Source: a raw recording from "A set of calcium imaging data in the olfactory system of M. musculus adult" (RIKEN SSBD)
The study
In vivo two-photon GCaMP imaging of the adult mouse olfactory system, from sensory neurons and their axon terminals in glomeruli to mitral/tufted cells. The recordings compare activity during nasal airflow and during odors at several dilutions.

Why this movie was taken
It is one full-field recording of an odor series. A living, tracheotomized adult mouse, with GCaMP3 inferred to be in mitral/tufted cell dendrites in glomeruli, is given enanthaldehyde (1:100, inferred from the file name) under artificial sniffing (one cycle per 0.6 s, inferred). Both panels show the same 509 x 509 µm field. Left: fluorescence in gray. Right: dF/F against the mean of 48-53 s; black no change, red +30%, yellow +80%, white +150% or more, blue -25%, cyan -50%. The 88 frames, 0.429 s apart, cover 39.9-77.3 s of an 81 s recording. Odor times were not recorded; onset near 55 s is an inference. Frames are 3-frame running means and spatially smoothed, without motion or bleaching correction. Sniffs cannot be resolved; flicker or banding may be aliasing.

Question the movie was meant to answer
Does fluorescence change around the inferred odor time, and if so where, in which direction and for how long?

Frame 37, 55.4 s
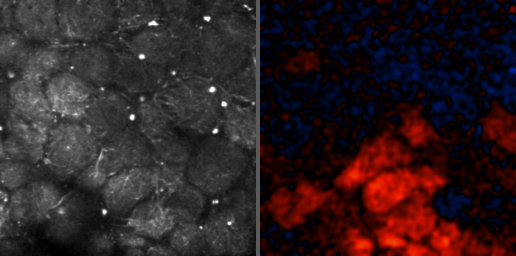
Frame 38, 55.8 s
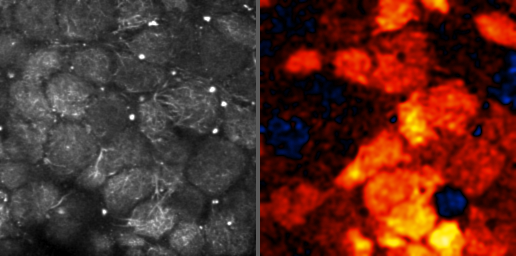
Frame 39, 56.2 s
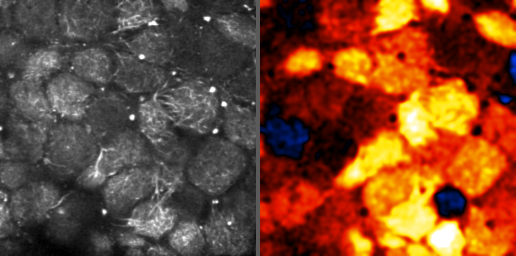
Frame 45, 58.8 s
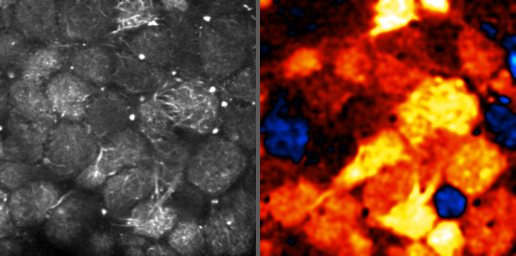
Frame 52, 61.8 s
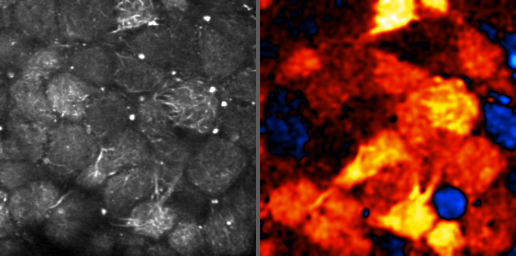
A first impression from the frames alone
One whole glomerulus is suppressed through the probable odor, recovers about two seconds after the shared collapse, then overshoots. Frames: the territory stays below reference with sharp borders while its neighbours are strongly raised. It deepens over seconds, to about 20% low per the notes, although those neighbours dim. It is near reference by 70.4-70.9 s and clearly raised from 71.7 s. Established: GCaMP can show a loss of calcium only if some was present at rest. Inference: these tufts have ongoing activity that the odor removes, through inhibition or loss of sensory input, and the rebound suggests a release process. The mismatch with neighbour activity argues against simple inhibition scaled to nearby excitation. The notes report the dip and recovery in two other recordings.

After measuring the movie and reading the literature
One smell-map unit dims, then rebounds
In all three recordings of one mouse's smell centre, one small unit drops below its resting calcium signal while a smell probably excites most of its neighbours, and about two seconds after they fall back it rises above where it started; the cause was not tested.

What could not be tested comes first: there is no blank-air trial, valve time, other dilution or structural channel, so the odor link is inferred and the mechanism untested.

In this field most glomerular territories brighten at about 55-56 s and fall together near 68 s. One small polygonal territory does the opposite in 3 of 3 recordings. It falls by 26, 18 and 12%, stays low until the others fall, and then settles 20, 30 and 31% above its 48-53 s level. Half-recovery comes at 70.1-70.5 s, about two seconds after the neighbours' half-collapse. None of 57 pre-odor windows shows such a dip. A dip and overshoot of 10% in all three movies occurs nowhere else in the field; at 5%, 82 pixels elsewhere pass.

Frame averaging blurs time by about 0.4 s and cannot make this sequence. Lateral shifts stay below half a pixel. During the overshoot nearby dark pixels are within one unit of baseline while the territory is seven to nine above it. Focus is less well excluded: the territory's texture matches its early image less well in the dip (0.82-0.83) than before or after (0.91-0.96), which signal loss and scatter could also cause.

One part of the first reading fails. Slow deepening while neighbours dim was taken as evidence against inhibition that follows nearby excitation. Scatter beside the territory fades over the same seconds, and subtracting it removes most or all of the deepening.

Loss of ongoing activity remains the best reading. The territory's two halves fluctuate together before the odor, and its resting brightness varies between recordings more than its trough (CV 12% against 4.3%). Against a fixed floor, the trough at 68.2-69 s still follows resting brightness, and among late-low blocks only 79 of 117 have a tighter floor. Near silence is therefore suggested, not shown.

Lateral inhibition, reduced sensory input and, for the overshoot, the odor's dilute tail all fit. The left neighbour's second rise at 69.2-69.8 s is compatible with each. Other territories are suppressed too, without recovery.

The kind of event is known. Odor-inhibited juxtaglomerular neurons are continuously active, and 4 of 7 fired above baseline after odor (PMC3578271). Suppressed mitral/tufted glomeruli are documented (PMC11908152), usually with reduced glutamate input (PMC8059884). What is left as new is the sequence in one whole glomerulus. The source paper was not reachable, so whether it plots these trials is unknown.

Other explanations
1. Residual dilute odor excites a glomerulus that strong odor suppressed (alternative cause of the overshoot only, about 20%). For: late rise, plateau to 77 s, and the left neighbour's second rise at 69.2-69.8 s, from +6, +9, -1% to +30, +47, +42%. Against: nothing direct; untested without valve times and dilutions.

2. Scatter from the rebounding left neighbour (about 3%). Against: adjacent dark pixels are at 0 to +0.9 units at 72-76.5 s while the territory is 7-9 above baseline; its far side rises as much; in replicates 2 and 3 it keeps rising after the neighbour peaks.

3. Motion or focus (about 5%). For: texture correlation falls to 0.82-0.83 in the dip, though loss of signal and neighbour scatter would also lower it. Against: frame shift at most 0.45 px, puncta +2-3% at 63-68 s and about 0 after (but +6-8% at 57-62 s, compatible with scatter), signature confined to this patch. Axial movement was not measured structurally.

4. Bleaching or reference choice (about 1%). Against: the rebound exceeds both 48-53 s and 40-47 s levels in 3 of 3.

5. Blood flow or absorption (about 3%). Not testable; the abrupt polygon edges do not favour it.

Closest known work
Nearest, PMC3578271 (passages read): mouse juxtaglomerular neurons with 'INHIBITED' odor responses, slow onset and often rapid return when odor ends; 7 of 7 recorded were continuously active, and 4 of 7 fired above prestimulus level afterwards. It also shows a location where odor lowered the dye signal, and OFF cells. Same: ongoing activity reduced, then rebound. Left as new: the sequence across a whole glomerular territory, 1 glomerulus in 3 recordings.

PMC11908152 (passages read): awake M/T glomeruli by two-photon; 125 suppressed more at higher concentration, 92 suppressed at low and excited at high; suppression scales with mean excitation. Same: whole glomeruli suppressed beside excited ones. Differs: awake, no rebound in the parts read.

PMC8059884 (passages read): suppressed M/T calcium in 1.8% of anesthetized and 21% of awake glomerulus-odor pairs; the abstract says nearly always with suppressed glutamate. Bears on mechanism; no rebound in the passages read.

PMC8127944 (passages read): extends its response window by 1 s because inhibition can induce rebound excitation in tufted cells (citing Cavarretta 2018, not opened).

PMC3610170 (passages read): offset responses in awake mice can follow sniff bursts; less applicable if sniffing is artificial, as inferred.

PMC5719977: searched for rebound and offset terms, no match.

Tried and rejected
- Gradual deepening as evidence against inhibition scaled to neighbours: not kept, because local scatter fades over the same seconds. The full-weight correction may over-subtract; weights fitted to a flat floor are 0.35-0.58.
- Overshoot as spill-over from the left neighbour: rejected.
- Lateral motion: rejected. Axial motion only indirectly limited, and the texture test did not clear it.
- Suppression unique to this territory: rejected; dip plus overshoot is unique at a 10% threshold, with 82 px elsewhere at 5%.
- A trial-invariant floor for all late-suppressed territories, claimed in my first draft: narrowed. 7 of 9 clusters, 79 of 117 blocks, and not at 68.2-69 s for the polygon.
- Trial-order effect: resting F and dip size fall with file number, but three files in unknown order cannot support a trend.
- Processing as the cause: the 3-frame mean and spatial smoothing can shift times by about 0.4 s and blur edges by a few µm; they cannot create a dip of over 10 s with an opposite sign afterwards. The gray values are not clipped here, and the dF/F panel agrees. Both panels derive from the same recording. The excerpt stops at 77.3 s, so the end of the overshoot is unseen.

